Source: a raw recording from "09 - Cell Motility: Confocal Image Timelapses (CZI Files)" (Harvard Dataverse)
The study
Live cells with a constitutive red reporter were imaged hourly in hydrogels (3D culture inferred) in four sessions. There were three conditions (Control, Stiff, CondMed; inferred to mean untreated, gel stiffening and conditioned medium), each with three gels and three fields per gel. Species, cell type and gel composition are not stated.

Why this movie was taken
It is one of many routine recordings made for cell tracking, not chosen for an event. This is Stiff, gel 3, field 2, last session: 10 frames, 1 h apart, labelled hours 65-74 (file clocks suggest up to 1 h earlier). Hour 0 and treatment timing and dose are unknown. Confocal, 10x/0.30; both panels show the same 639 µm field, 1.07 µm/pixel. Left, grey: red reporter, maximum projection of 27 planes (nominal step 5.67 µm), so depth is lost. Right: the same signal in red over brightfield, middle plane only, used to track gel drift. Fluorescence is lightly smoothed, gamma 0.65, and the brightest parts saturate. Drift in xy and focus is uncorrected: motion shared by the whole field is gel or stage drift, and cells can brighten or fade by entering or leaving the imaged depth. Lack of red does not mean lack of reporter.

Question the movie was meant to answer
Do cells in this gel change position or shape over 9 h, once motion shared by the whole field is taken into account, and if so how?

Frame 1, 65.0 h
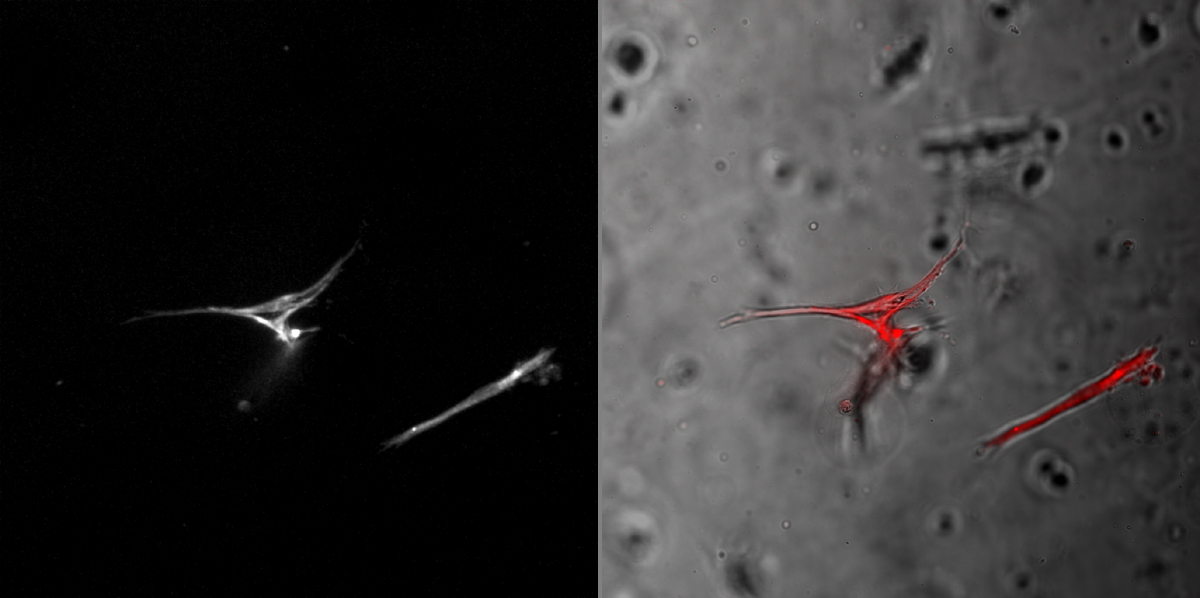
Two strongly labelled, elongated cells sit in the hydrogel, spread and polarised, with shapes typical of mesenchymal, fibroblast-like cells, although the cell type is not stated. In other 3D gels, such cells extend actin- and microtubule-supported protrusions, grip the matrix through integrins where ligands exist, and pull with actomyosin. To advance they must also release their rear and either squeeze through the mesh or degrade it. Stiffening can strengthen adhesion and tension, yet a denser network can also trap cells. This recording tests whether these two move or reshape over 9 h, though on its own it cannot show that stiffness is the cause.

One cell is branched: two long arms, spanning roughly 260 µm, meet at a compact body with a very bright spot and a short side process. A blurred extension below suggests another process leaving the sharply imaged depth. The other is a spindle about 210 µm long, frayed at one tip, with dim rounded lobes beside the opposite end that could be blebs, vesicles or remnants of a neighbour. Lengthwise strands in both cells may be cytoskeletal bundles or membrane folds; the reporter's localisation is unknown. Round and rod-like bodies without red may be unlabelled, dead or out-of-plane cells. Direction of travel cannot yet be judged.

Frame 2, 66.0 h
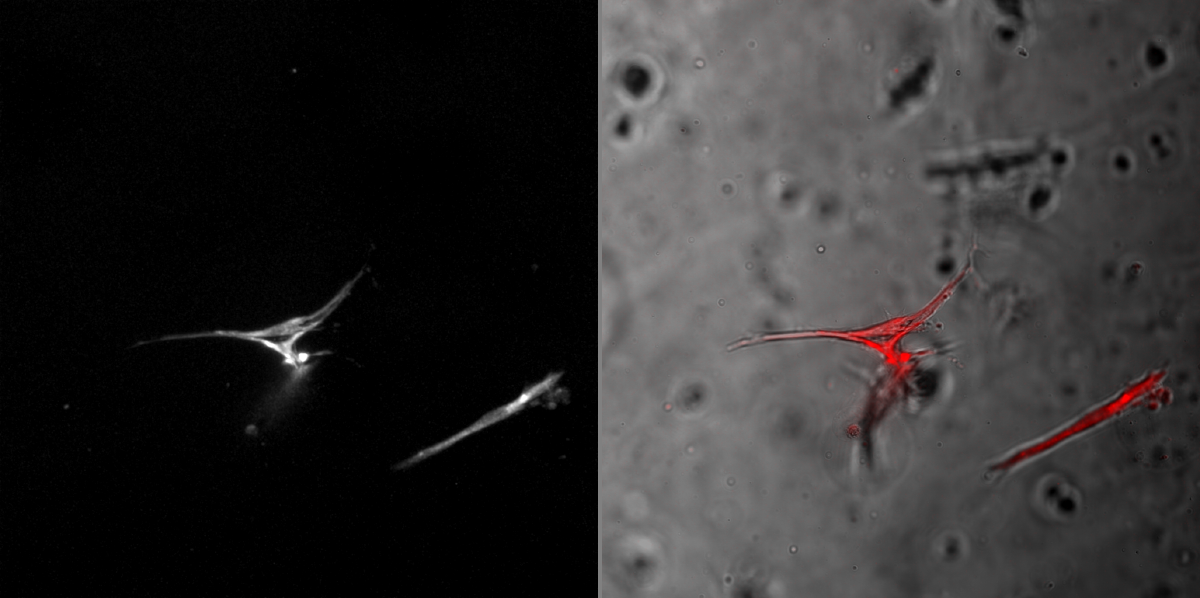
Neither cell migrated measurably over this hour: both held their places in the gel. The whole field slid about 27 µm, and unlabelled bodies, small debris and both red cells shifted by nearly the same amount in the same direction, so this is gel or stage drift. The branched cell kept its bright body, long arms and short side process in register with the surrounding gel. Its protrusions are probably anchored in the matrix and balanced against one another, so tension persists without a dominant front pulling the body forward; no force or adhesion was measured.

The spindle cell kept its long axis, but its tip farther from the rounded lobes lost its frayed edge and dimmed, as did the small bright spot near it. A retraction of several micrometres is possible, but that end may simply have shifted in depth. The lobes moved with the cell and gel, so they show no shedding or independent movement.

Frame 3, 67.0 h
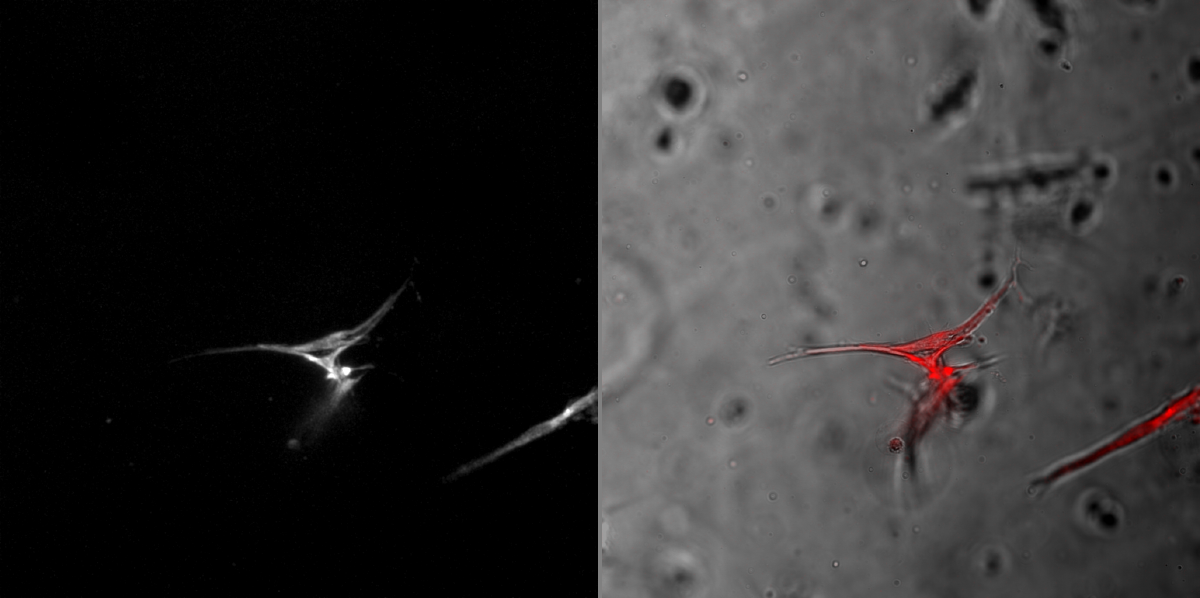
Neither cell shows measurable migration over this hour. The gel slid about 48 µm, faster than before, and the unlabelled bodies, the branched cell's bright body and both its arm tips, and the spindle's bright spot all moved together to within a few micrometres. The branched cell keeps its arm angles and lengths, which fits protrusions still held by the surrounding matrix, though physical confinement without strong pulling would look the same.

Below its bright body, the base of the downward process is sharper, and a second short side branch is resolved. The cell could have extended this branch, but a focus shift is likelier: the upper arm and the spindle's near tip dimmed as the lower process sharpened.

The spindle's labelled near tip again seems several micrometres shorter, yet its brightfield outline followed the gel, which weakens the retraction suggested at 66 h. Its other end and most of the rounded lobes have left the field, so its full length can no longer be followed.

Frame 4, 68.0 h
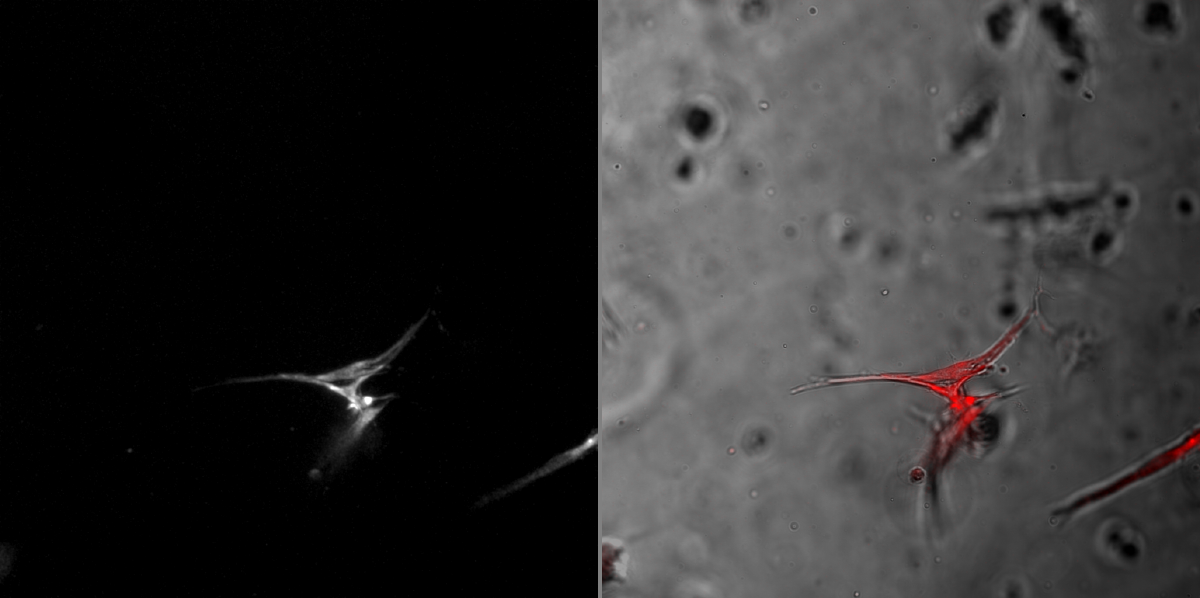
Neither cell migrates measurably this hour. The gel carried everything about 40 µm in the same direction as before, and after allowing for that shift, the branched cell's bright body, both arm tips and the dim round body near its lower process stay within a few micrometres of the unlabelled bodies. Three hours of unchanged architecture fit a cell held at several points, probably by adhesions, by the surrounding mesh or by both. The recording cannot separate these.

The spindle's reporter signal now ends about 10 µm farther back, and the shaft is dimmer, while its brightfield tip and bright spot follow the gel. The membrane therefore shows no clear retraction. The cell is probably sinking or rising out of the imaged depth; cytoplasm withdrawing from a thin tip is possible but less likely, because the branched cell's lower process has become slightly clearer, again suggesting a focus shift.

A faintly labelled object has entered at the field edge, as the drift would predict. It may be a third cell, but it is too incomplete to identify.

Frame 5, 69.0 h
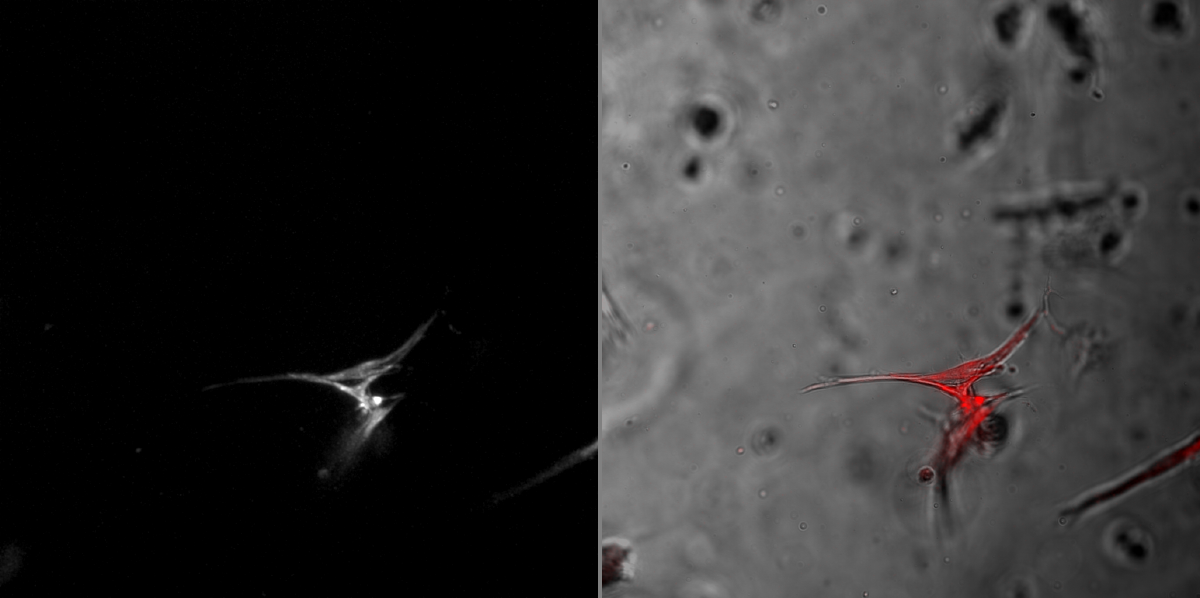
The branched cell still holds its place in the gel, now under a gentler test. Drift slowed from about 40 µm to about 10 µm this hour, and the cell's bright body and both arm tips slowed with it, staying within a few micrometres of the unlabelled bodies. Its position is evidently tied to the matrix; any pulling by its arms is either balanced or too weak to move the body.

The downward process shows a sharper base with lengthwise strands, and the small rounded body near its far end is slightly clearer. A short curved fragment beyond the upper arm's tip is also clearer and matches the fork there in brightfield, so it is probably a fine branch or membrane remnant coming into focus rather than new growth.

The spindle's reporter fades further and ends nearly 10 µm farther back, but its brightfield tip keeps close to the gel's motion, again favouring loss of focus over retraction. Its bright spot has drifted out of the field.

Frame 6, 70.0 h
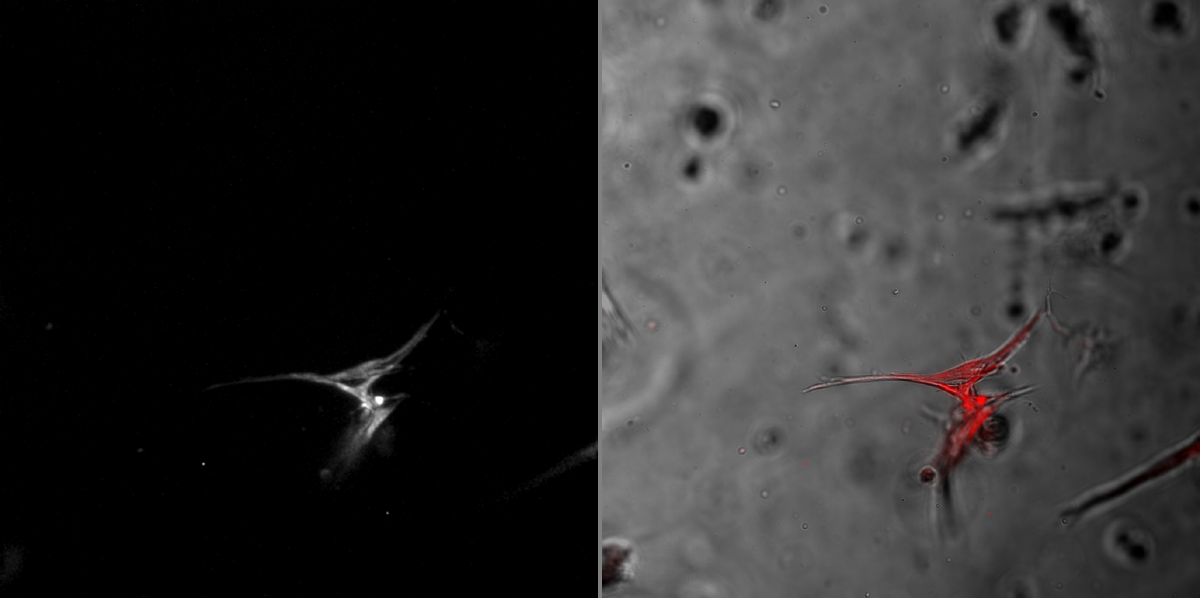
The branched cell remains fixed in the gel, and drift has nearly stopped, so this is the clearest test so far. Its bright body and arm tips moved only about 2 µm, in step with nearby debris, leaving no measurable migration. Its arms keep their lengths and angles, consistent with stable anchorage or confinement. The curved fragment beyond the upper arm and the rounded body by the lower process sharpen in brightfield without clear displacement, so a small focus change is likelier than growth.

The spindle cell's shaft loses more than half of its remaining reporter signal this hour, although its outline and tip stay in place. The branched cell's body dims by less than a tenth, so neither uniform bleaching nor a shared fall in brightness can explain the spindle's loss. Its brightfield edges are less crisp than at 65 h, while the branched cell's lower process gains signal. The spindle is therefore probably still passing out of the imaged depth, with the gel tilting or sinking around it; local loss of reporter or thinning of cytoplasm cannot be excluded. Nothing here establishes retraction or death.

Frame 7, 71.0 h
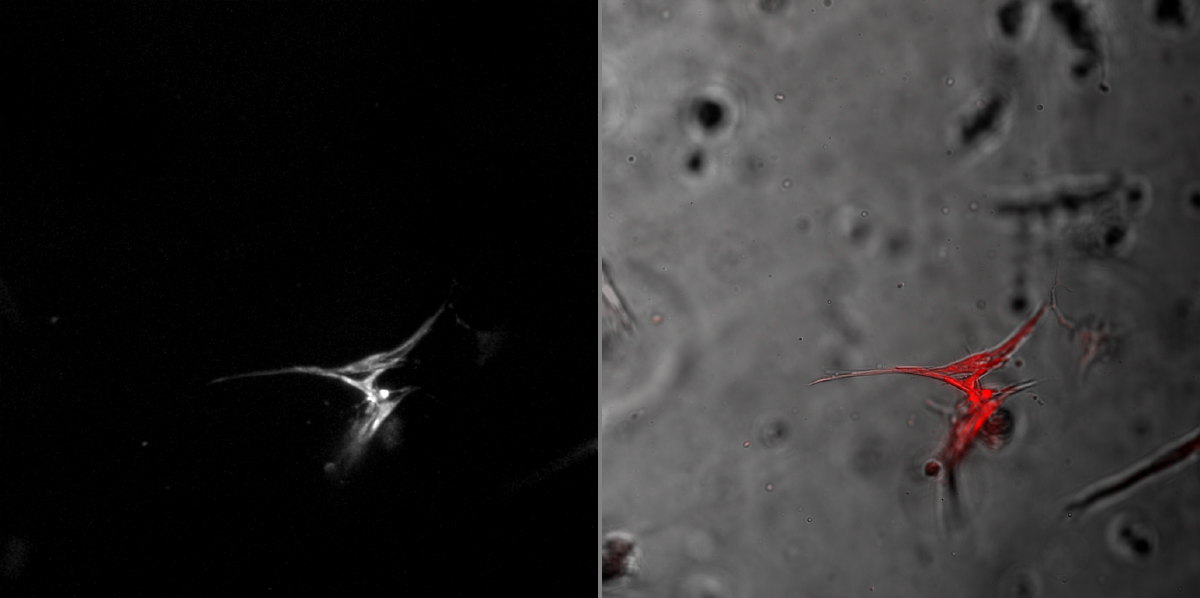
The branched cell still does not migrate. The unlabelled bodies, its bright spot and both arm tips all moved about 6-9 µm in nearly the same direction, leaving only a few micrometres, too little to call movement. Its arm angles persist, so it remains held by adhesion, confinement or both.

The reporter in its body brightens by about a third. Cells in another field of this gel and in a control gel brighten by a similar amount over the same hour, so this rise belongs to the recording session rather than to this cell's expression. Two structures gain several-fold more: the rounded body beside the lower process, and a roughly triangular patch to which the curved fragment beyond the upper arm's fork now appears to lead. The patch matches a frayed structure already present in brightfield, so it is probably entering the imaged depth rather than newly spreading. It could be a thin, flattened end of the same cell, or part of a neighbour touching it; continuity is not resolved.

The spindle's reporter halves again against this general rise, while its outline follows the gel. That opposite change fits a depth shift that takes one cell out as other parts come in, though reporter loss remains possible. There is still no retraction.

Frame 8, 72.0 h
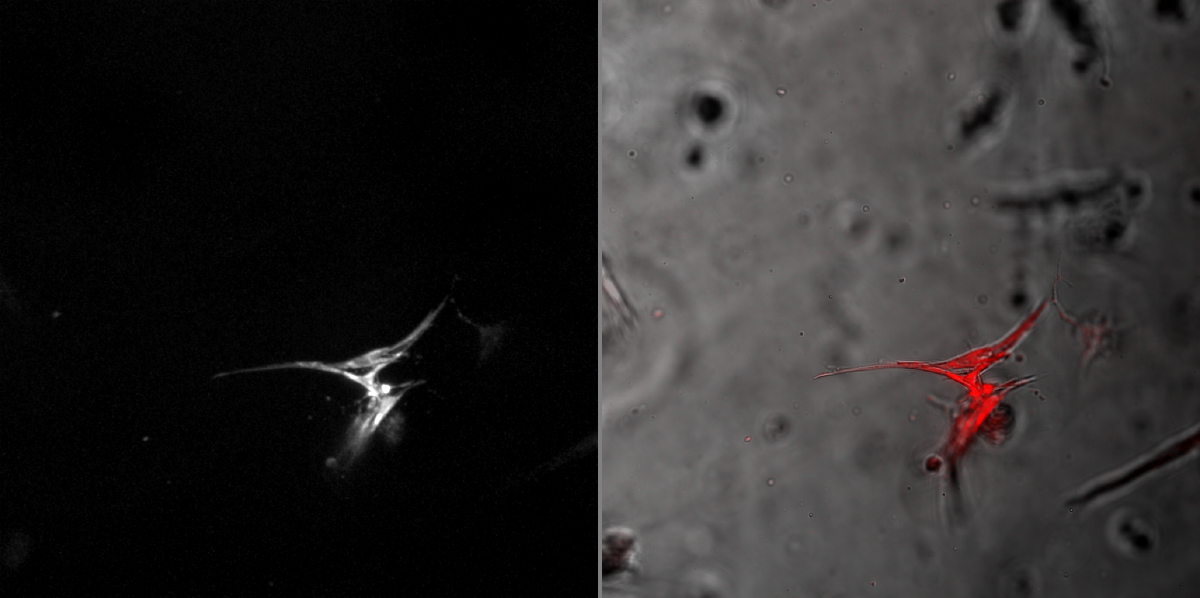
The branched cell begins to draw in the far tip of its long arm while its body stays where it was. The unlabelled bodies and its bright spot share a shift of about 5-6 µm, and the bend partway along the arm and the upper arm's tip move with them, but the far tip lies about 4 µm closer to the body than the gel's motion predicts, in both reporter and brightfield. The arm became sharper and brighter over this hour, so loss of focus is an unlikely explanation. A faint thread marks the place where the tip had been. The cell has probably let go of the matrix at that end, as actomyosin pulling can do when a distal adhesion weakens; in other migrating cells, retreating ends leave such retraction fibres behind [PMC9786993]. One hour's change is small, so whether the arm keeps shortening is open.

The strand from the upper fork to the triangular patch is clearer, making a connection more plausible, but brightfield had already shown the patch, so growth is not indicated. Small labelled puncta also stand out beside the lower process; they may be vesicles, fragments or fine process tips newly in focus.

The spindle's reporter stays barely visible and changes little, although the branched cell brightens again. Its outline follows the gel, so it still shows no retraction.

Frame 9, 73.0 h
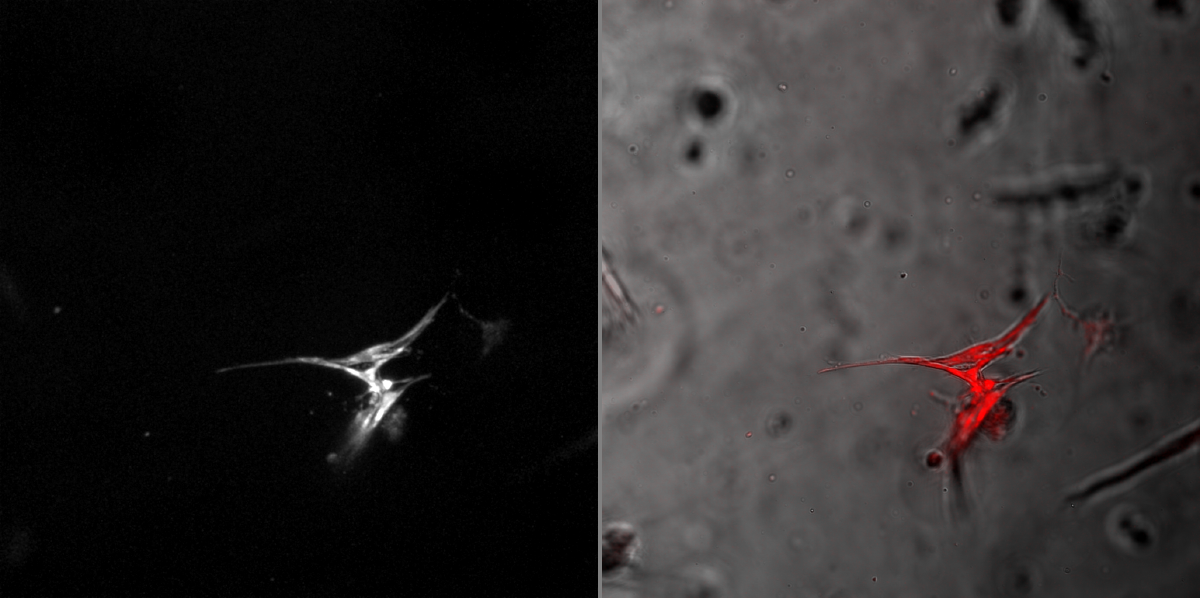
The branched cell goes on retracting its long arm. Debris, the unlabelled bodies and the cell's bright spot share a shift of about 5 µm, and the side twig partway along the arm stays with them, but the far tip ends about 3-4 µm closer to the body than the gel's motion predicts. The step matches the previous hour's in direction and roughly in size, and the tip is a well-defined, sharply focused end, so this is probably steady release and reeling-in of a weakly held tip. The other arm and the body do not follow or compensate: the pull is taken up by anchorage or confinement, and the cell shortens rather than travels.

The reporter in the short side process reaches several micrometres farther along the branch, but its brightfield outline follows the gel. Cytoplasm filling an existing process is possible, though a focus change is likelier because the rounded body beside the lower process also becomes better defined, as a cluster of labelled lobes. The triangular patch and its strand keep their form, arguing against active spreading there.

The spindle's reporter is fainter again while its outline stays with the gel: there is still no sign of retraction, and the cause of the dimming remains unresolved.

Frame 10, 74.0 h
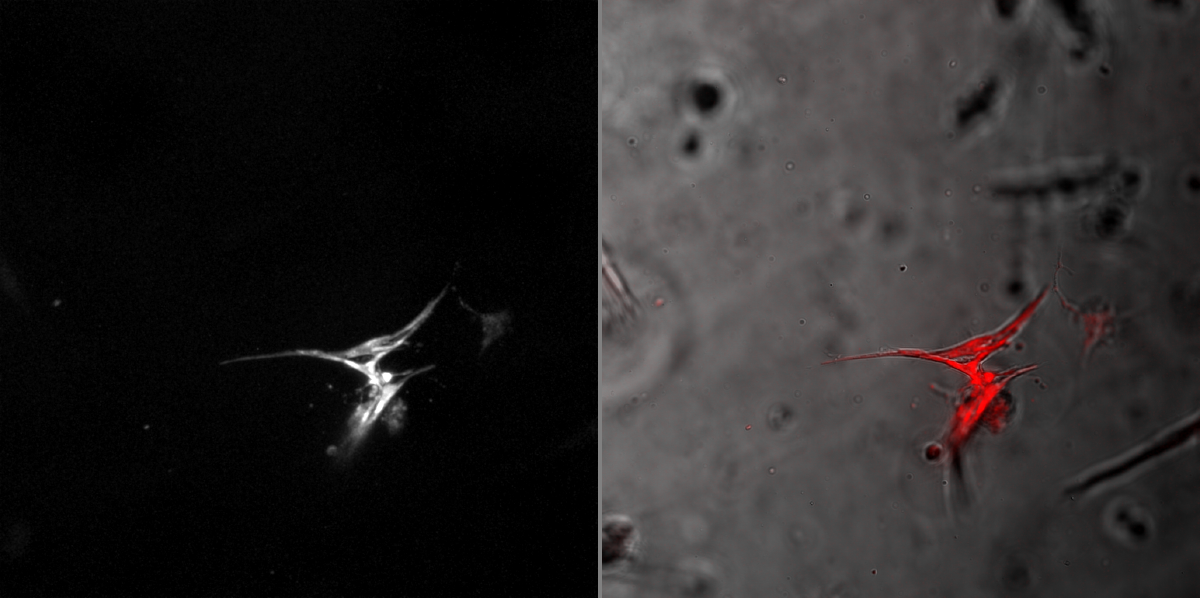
The branched cell ends the recording with its body in place and its long arm still shortening. Debris, the unlabelled bodies and its bright spot share a shift of about 8 µm, and the upper arm tip stays within a micrometre or two of it, while the long arm's far tip lies about 4 µm closer to the body than the gel's motion predicts. With similar steps in the two hours before, the tip has drawn in by about 10-12 µm in three hours. A small brightfield speck remains in the gel where the tip used to be, as a membrane or adhesion remnant would. Detachment under contraction explains this best, though neither force nor adhesion was measured. In fibrin gels, fibroblasts can likewise extend and retract processes while the body stays put, perhaps for lack of traction [PMC4623072].

The short side process carries reporter several micrometres farther, again along an existing brightfield outline. Cytoplasm may be filling it, but the rounded, lobed body below and the triangular patch also sharpen, so focus may contribute.

The spindle is barely labelled, yet its outline remains. Over 9 h, neither cell measurably migrates; the branched cell retracts one end while its body stays held. Whether stiffening causes this needs comparison with the control gels.

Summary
Two elongated, probably mesenchymal-type cells occupy the hydrogel. In other 3D gels, such cells move by gripping the matrix with protrusions, pulling with actomyosin and releasing the rear; dermal fibroblasts in synthetic gels are multipolar, with the adhesion protein vinculin at their protrusion tips [PMC3857815]. Here the branched cell keeps its arrangement from 65 to 74 h: two long arms, a short side process and a downward process meet at one compact body. Opposed anchors or tight mesh around it could explain this; neither was measured. The gel carried the cells roughly 110 µm by about 70 h, then partly turned back, and the branched cell followed nearby debris throughout. From 71 to 74 h its long arm's tip drew steadily closer to the body, about 4 µm per hour and 10-12 µm in all, leaving a faint remnant where it had been. Meanwhile the downward process, a lobed rounded body beside it and a patch beyond the upper arm became far brighter and sharper, probably by entering the imaged depth. The spindle lost over 95% of its reporter signal between 65 and 74 h, yet the part remaining in the field kept its outline and position; it was probably leaving that depth.

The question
The movie answers this for the branched cell: it does not migrate, but it changes shape at one end. Between the 65 and 74 h frames its body stays within about 4 µm of in-focus debris nearby. Blurred bodies at other depths slid by about 17 µm relative to it, more likely shear or tilt of the gel than migration, because debris in the cell's own plane kept pace with it. The long arm's shortening, seen at 72, 73 and 74 h in reporter and brightfield, is the one clear shape change; the arm was coming into sharper focus at the time, so loss of focus does not explain it. Reporter extending along the side process follows an existing outline, so growth is unproven. The spindle leaves the field in part by 67 h, so only its near end is tested. Stiffening's role cannot be judged here: in one control field the labelled cells also stayed within about 5 µm of the gel.

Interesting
First, the long arm retracts without moving the body. It shortens in three similar hourly steps and leaves a thread, then a speck, at its old end (72, 73, 74 h). Local adhesion release under contraction, leaving a retraction fibre, fits best (moderate confidence in the mechanism, high in the shortening). Faster 3D imaging, adhesion markers, bead-tracked gel deformation and myosin inhibition would test it.

Second, the spindle's reporter fades while its outline stays in place (67, 70, 74 h). Its brightfield edges lose crispness as other structures sharpen, favouring an axial shift of the gel (moderate confidence). The projection should span planes around the brightfield one, so this is not settled, and leakage through a damaged membrane remains possible (low confidence). Labelled cells in another field of this gel and in a control gel all dim by about 20-40% to about 69-70 h and brighten afterwards, so modest shared changes say nothing about expression. A viability dye and a deeper stack would test it.

Third, a strand links the upper arm toward a triangular labelled patch (72, 74 h). It could be a flattened process, a neighbour contact or a membrane remnant; the structure is fairly certain, continuity is not. High-resolution stacks with membrane dye and two-colour mixed cells would distinguish these.

